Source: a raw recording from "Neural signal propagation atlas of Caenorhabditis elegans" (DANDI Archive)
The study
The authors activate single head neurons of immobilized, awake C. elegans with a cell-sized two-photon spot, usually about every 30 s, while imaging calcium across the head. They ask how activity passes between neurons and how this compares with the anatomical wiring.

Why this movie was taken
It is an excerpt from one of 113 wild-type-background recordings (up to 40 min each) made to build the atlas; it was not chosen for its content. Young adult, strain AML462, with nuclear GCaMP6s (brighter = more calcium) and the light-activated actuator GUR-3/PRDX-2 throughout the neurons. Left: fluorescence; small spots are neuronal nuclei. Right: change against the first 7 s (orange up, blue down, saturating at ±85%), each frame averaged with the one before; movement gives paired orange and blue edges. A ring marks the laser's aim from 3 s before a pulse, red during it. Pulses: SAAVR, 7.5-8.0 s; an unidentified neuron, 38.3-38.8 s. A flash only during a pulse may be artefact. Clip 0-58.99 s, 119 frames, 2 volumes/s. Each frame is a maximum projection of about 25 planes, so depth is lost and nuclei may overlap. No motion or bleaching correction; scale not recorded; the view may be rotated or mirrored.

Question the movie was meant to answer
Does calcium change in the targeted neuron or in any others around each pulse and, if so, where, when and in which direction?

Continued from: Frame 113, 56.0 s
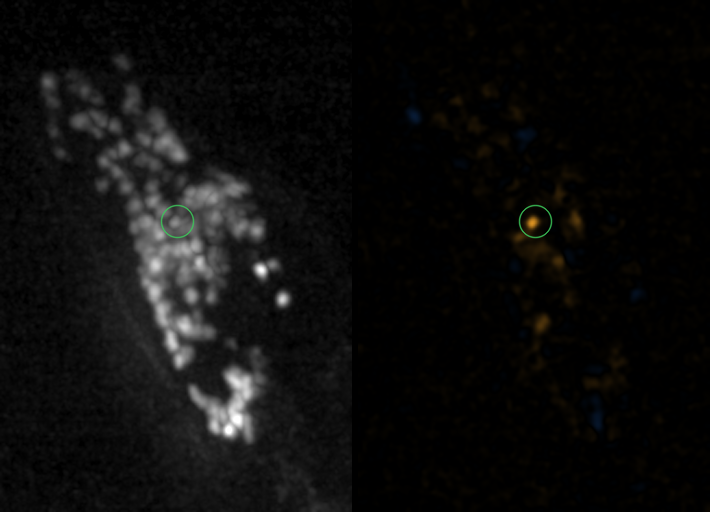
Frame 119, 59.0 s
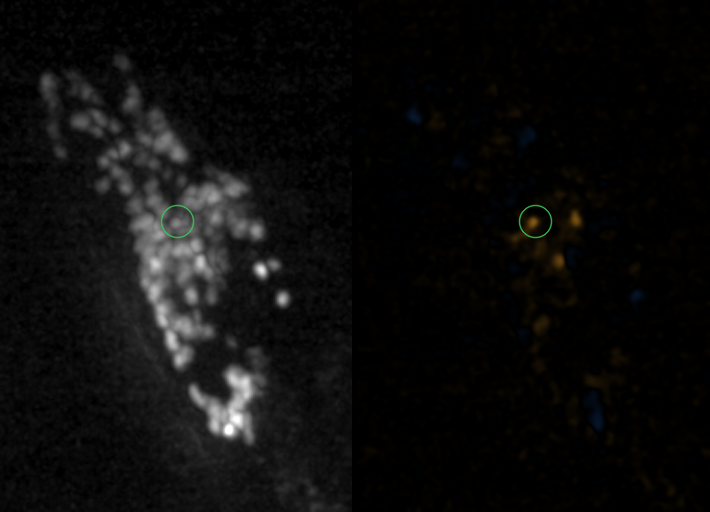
The second target is still clearing its calcium, about 20 s after its light pulse. Its nucleus keeps nearly double its resting signal at 59.0 s, with most of the loss coming by 57.5 s and little after. The slowing decline fits GCaMP6s and nuclear calcium decaying after entry has largely stopped, perhaps with some lingering GUR-3/PRDX-2 drive. The neuron at SAAVR's position keeps only a small residual rise, which continues to fade.

The posterior ganglion neuron stays about 40% up through 57.5 s, then fades to near its earlier level by 59.0 s, so its transient lasted roughly 13 s. The flank rise becomes compact and nucleus-sized, about 50% up on average; it dips at 58.0-58.5 s but does not disappear. A second small rise beside the ganglia has a fall next to it, so movement explains it better. The isolated neuron's weak fall remains unconvincing.

Overall, each aimed position showed a strong calcium increase seconds after its own pulse, SAAVR's after a small immediate one. The posterior ganglion neuron is the best candidate for a downstream response, but propagation stays unproven, because a single trial cannot separate it from spontaneous activity.

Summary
The worm's head neurons signal largely through graded depolarization, which admits calcium and passes to partners through synapses, gap junctions and neuropeptides. Here light acting on GUR-3/PRDX-2 should depolarize one neuron, and nuclear GCaMP6s reports the calcium that follows. The network stayed near baseline until SAAVR's pulse (7.5-8.0 s). A small rise of about 20-30% at its position began by 8.0 s and persisted to 11.5 s. Calcium then climbed steeply from 12 s to about 190% above rest and stayed high until 37.5 s, probably through sustained calcium entry. It began to decline at 38.0 s, just before the second pulse, and was still about 25% up at 56.0 s. The second target stayed quiet through its pulse (38.3-38.8 s), began rising at 41.0 s, steepened after 42.0 s and peaked near four times its resting signal around 45 s. It started recovering around 50 s and was still nearly double at 59.0 s. One untargeted posterior ganglion neuron rose by about 50% from 45 s; other neurons showed mostly weak, fluctuating changes.

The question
The movie answers this partly. Calcium rose at both aimed positions: at SAAVR's slightly by 8.0 s and strongly from 12 s, about 4.5 s after its pulse began (16.0 and 23.0 s), and in the second target from 41.0 s, about 2.7 s after its own (43.5 and 45.5 s). Neither strong rise was a laser flash, because the light was already off. Two delayed rises, each at its own target, make evoked activity likely, and ADER in another worm of this dataset also rises slightly at its pulse and then steeply about 4 s later. Single trials still cannot exclude coincidence. Propagation is unresolved. The best candidate is the posterior ganglion neuron (45.0-58.5 s), whose close neighbours barely changed and whose earlier rises averaged only about 15%. A flank neuron (from about 52 s; 59.0 s) is a weaker candidate. No convincing decrease appeared in an untargeted neuron; the isolated neuron's weak fall predates the first pulse.

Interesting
1. Both targets rose steeply only seconds after the light, SAAVR after a small immediate step. Slow GUR-3/PRDX-2 signalling may bring each cell to a threshold where voltage-gated calcium channels open. I am fairly confident of the delay, less of its cause. Repeat pulses at several intensities, include actuator-free controls, and record voltage.

2. Strong elevation lasted nearly 30 s at SAAVR's position but only about 12 s in the second target. The cells may differ in plateau currents, calcium clearance or recurrent input. The difference is clear here, but one trial per cell cannot establish a cell property. Repeat it in identified neurons, with calcium-channel mutants and with transmission blocked (*unc-13*, *unc-31*).

3. The posterior ganglion neuron rose about 6.5 s after the second pulse, as the second target neared its peak, and fell back as that cell recovered. It could be a downstream partner, or spontaneously active; confidence is low to moderate. Identify both cells, then repeat the pulse and omit it in interleaved trials. SAAVR's decline, by contrast, began before the second pulse, so inhibition by the second target is not needed to explain its onset.

